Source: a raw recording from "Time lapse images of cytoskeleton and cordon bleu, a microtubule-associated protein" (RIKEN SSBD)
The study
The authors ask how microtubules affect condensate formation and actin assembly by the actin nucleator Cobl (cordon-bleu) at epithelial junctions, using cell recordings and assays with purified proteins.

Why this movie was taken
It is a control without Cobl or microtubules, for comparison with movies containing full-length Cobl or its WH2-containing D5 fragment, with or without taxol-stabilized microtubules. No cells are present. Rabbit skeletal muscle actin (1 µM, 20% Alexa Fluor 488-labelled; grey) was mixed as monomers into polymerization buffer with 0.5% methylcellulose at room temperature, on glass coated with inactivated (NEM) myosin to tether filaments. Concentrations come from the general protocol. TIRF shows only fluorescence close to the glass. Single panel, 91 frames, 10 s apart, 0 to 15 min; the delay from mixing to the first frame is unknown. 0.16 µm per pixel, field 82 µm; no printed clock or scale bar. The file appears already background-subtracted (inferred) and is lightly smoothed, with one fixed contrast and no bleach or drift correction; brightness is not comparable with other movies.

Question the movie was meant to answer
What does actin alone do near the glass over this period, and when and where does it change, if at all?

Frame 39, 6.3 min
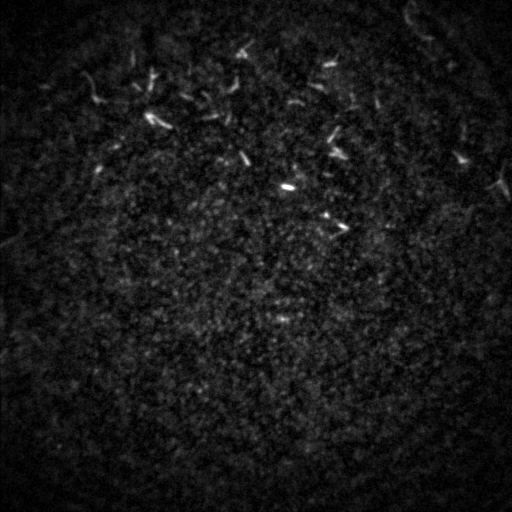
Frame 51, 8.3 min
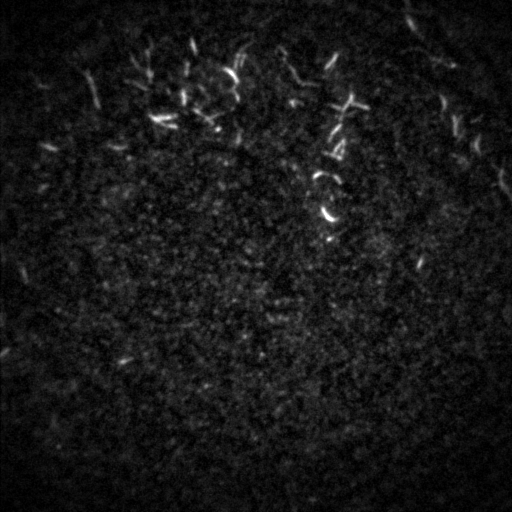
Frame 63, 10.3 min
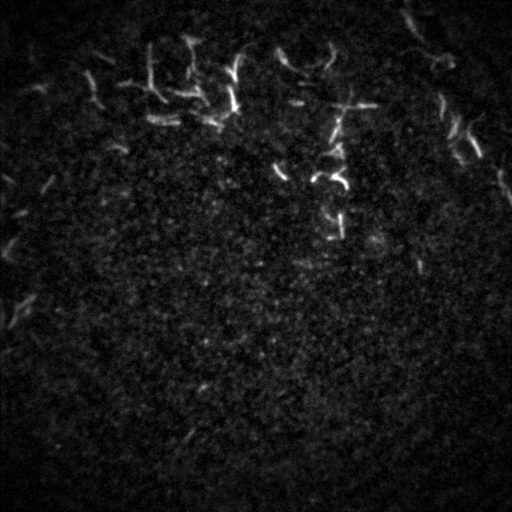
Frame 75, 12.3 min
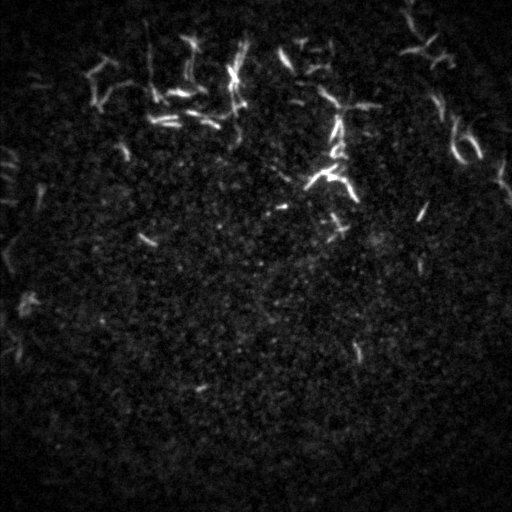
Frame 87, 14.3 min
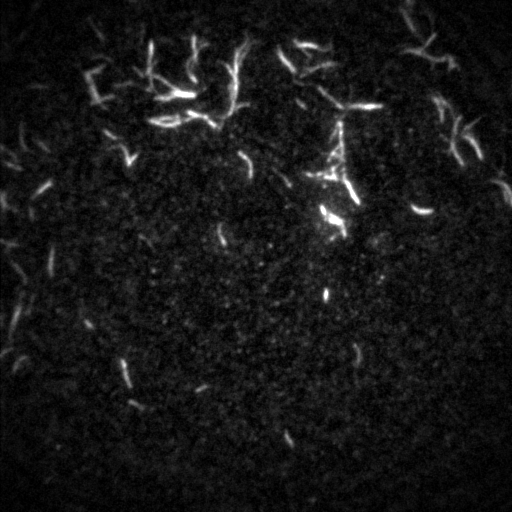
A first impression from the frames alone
One site holds a filament of about 2 µm for ten minutes without growth, with an apparent change of occupant. Seen: a faint arched filament of roughly 2 to 2.5 µm sits at the same place in nearly every sampled frame from 4.7 to 9.8 min. From 10.2 min a brighter, straighter filament of similar length lies there to the end, sometimes tilted (12.8, 14.3 min). Known: a free barbed end in about 1 µM actin should add 1.5 µm or more per minute, so a growing filament would have become far longer. Inference: either one filament with a blocked end shifted its pose and height, or the first dimmed and a second of similar length landed on the same spot. The rise in brightness after slow dimming favours replacement and a small sticky slot. Neither case is explained by simple assembly in 1 µM actin.

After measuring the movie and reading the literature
Second actin filament landed on a stationary one
In one spot of a test-tube movie of pure actin, a ready-made filament about 2.4 micrometres long settled on the glass and did not visibly lengthen for more than five minutes, and then a second short filament landed on top of it instead of replacing it.

What cannot be shown comes first. The cause of the landing and alignment is untested, because every movie contains methylcellulose and myosin-coated glass. A wider stacking rule was tested and came out mixed, so the claim is held to one site.

The first reader noticed a short actin filament that kept its place for ten minutes, apparently with a change of occupant. The stationary filament is real. The site is empty through frame 25; in frame 26 a filament about 1.6 µm long is already there, and by frame 29 it is fixed as an arch. Its length reads 2.3-2.5 µm in 31 of 32 frames to frame 60, and its ends move no more than about 0.1-0.2 µm. A free barbed end in 1 µM actin should add about 8 µm in that time. Fading is smooth, within the range of other filaments, so bleaching is the likely cause.

The exchange is an addition. A visitor overlies the arch in frame 51 only. In frame 61 a second filament lands across it, a step of ten times the scatter, and the two are visible together for five frames. In frame 66 the bright signal follows the arch. The added light per micrometre fits one filament. A further step at frame 78 is followed by swinging poses that cannot be resolved. One of the two lasting additions was therefore seen to line up.

Lack of lengthening is not special to this site. None of 44 dimming filaments in the movie gained more than 2.5 µm in two minutes, although 14% gained more than 1 µm, and the three other movies opened agree.

Landing on occupied ground is less general. Up-steps were more frequent on filament footprints than on ground 1.3-2.2 µm away in three of four movies. But in the main movie down-steps were as frequent (25 against 22 of 158), and in both Cobl movies more so. Alignment exceeded chance at landing, where the detector favours it, and did not increase after a minute. Swinging and exchange may explain much of the excess.

Methylcellulose at 0.5% is known to bundle actin, at higher actin concentration, and remains the preferred cause here; a sticky surface patch is a strong rival. Blocked ends, scarce active monomer or a lifted tail could explain the missing growth, which was steady in another TIRF study. The file is smoothed and apparently background-subtracted; this could hide faint tips but could not create a one-frame landing with two filaments visible. The source paper could not be read. Two-colour actin without methylcellulose would decide.

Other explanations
1. Sticky NEM-myosin patch catching filaments independently: about 35%, compatible with addition. For: up-steps on ground 1.3-2.2 µm from filaments are somewhat more common than farther off in main (36 vs 22 of 632) and ctrl1 (41 vs 27 of 760), as a patch would give; later poses pivot. Against: the newcomer adopts the arch contour at frame 66, though a patch of that shape could do the same.
2. Replacement of the first filament (first reader's preference): about 5%. The arch stays visible in frames 61-65 and there is no empty frame. Later loss of the arch, after frame 78, cannot be excluded.
3. One filament changing pose or height: about 2%; two are visible at once.
4. Drift, focus or display change: about 3%; edges fixed, no whole-frame break.

For no growth (not separable): blocked or light-damaged ends; too little free monomer, since 1 µM is nominal; a growing tail lifted out of the evanescent field, made less likely by sharp fixed ends.

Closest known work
PMC2443286 (Köhler et al. 2008; passages opened) is nearest. Same: methylcellulose alone bundles actin, with a bundle network at 0.5%. Differs: 9.5 µM actin, 21 µm filaments, bulk and confocal, no single landings. Left as new: only a time-resolved view of one short filament landing on another, in one site; the cause is untested.
PMC10216264 (2023; passages opened): single-filament TIRF with crowders, growth 35.9 nm/s in dilute buffer and up to 61.3 nm/s in PEG. Differs: steady growth; here almost none.
PMC3281059 (2012; abstract only): Mg2+-driven bundling in a motility system.
PMC6195624 (passages opened): microtubule TIRF; no comparable actin assay in the passages returned.
Light-induced blocking of filament ends is a recalled lead, not found.

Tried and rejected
- Claim that networks generally grow by stacking and zipping: withdrawn after a check (down-steps as frequent as up-steps in main and more frequent in both Cobl movies; alignment does not rise; full-length Cobl not above the near control, p=0.1). Down-steps also include bleaching, so the comparison is imperfect.
- First landing detector: mostly background speckle. Second: recovers this site's landings at 26 and 61 but its lengths are diluted by speckle; not used for constant length in solution.
- Unselected length changes are larger (median 0.35 main, 0.85 ctrl1), because merges and newcomers are included; slow growers could hide there. The dimming-only choice may miss growers.
- Blocked ends versus monomer shortage: not testable from one colour without intensity calibration.
- Processing: the file is smoothed, 8-bit and apparently background-subtracted; raw frames are unavailable. Smoothing can blur ends by a pixel or two and background subtraction can hide faint extensions, but neither makes a one-frame step or two filaments. My window averages (6-9 frames) are backed by single frames in checks.

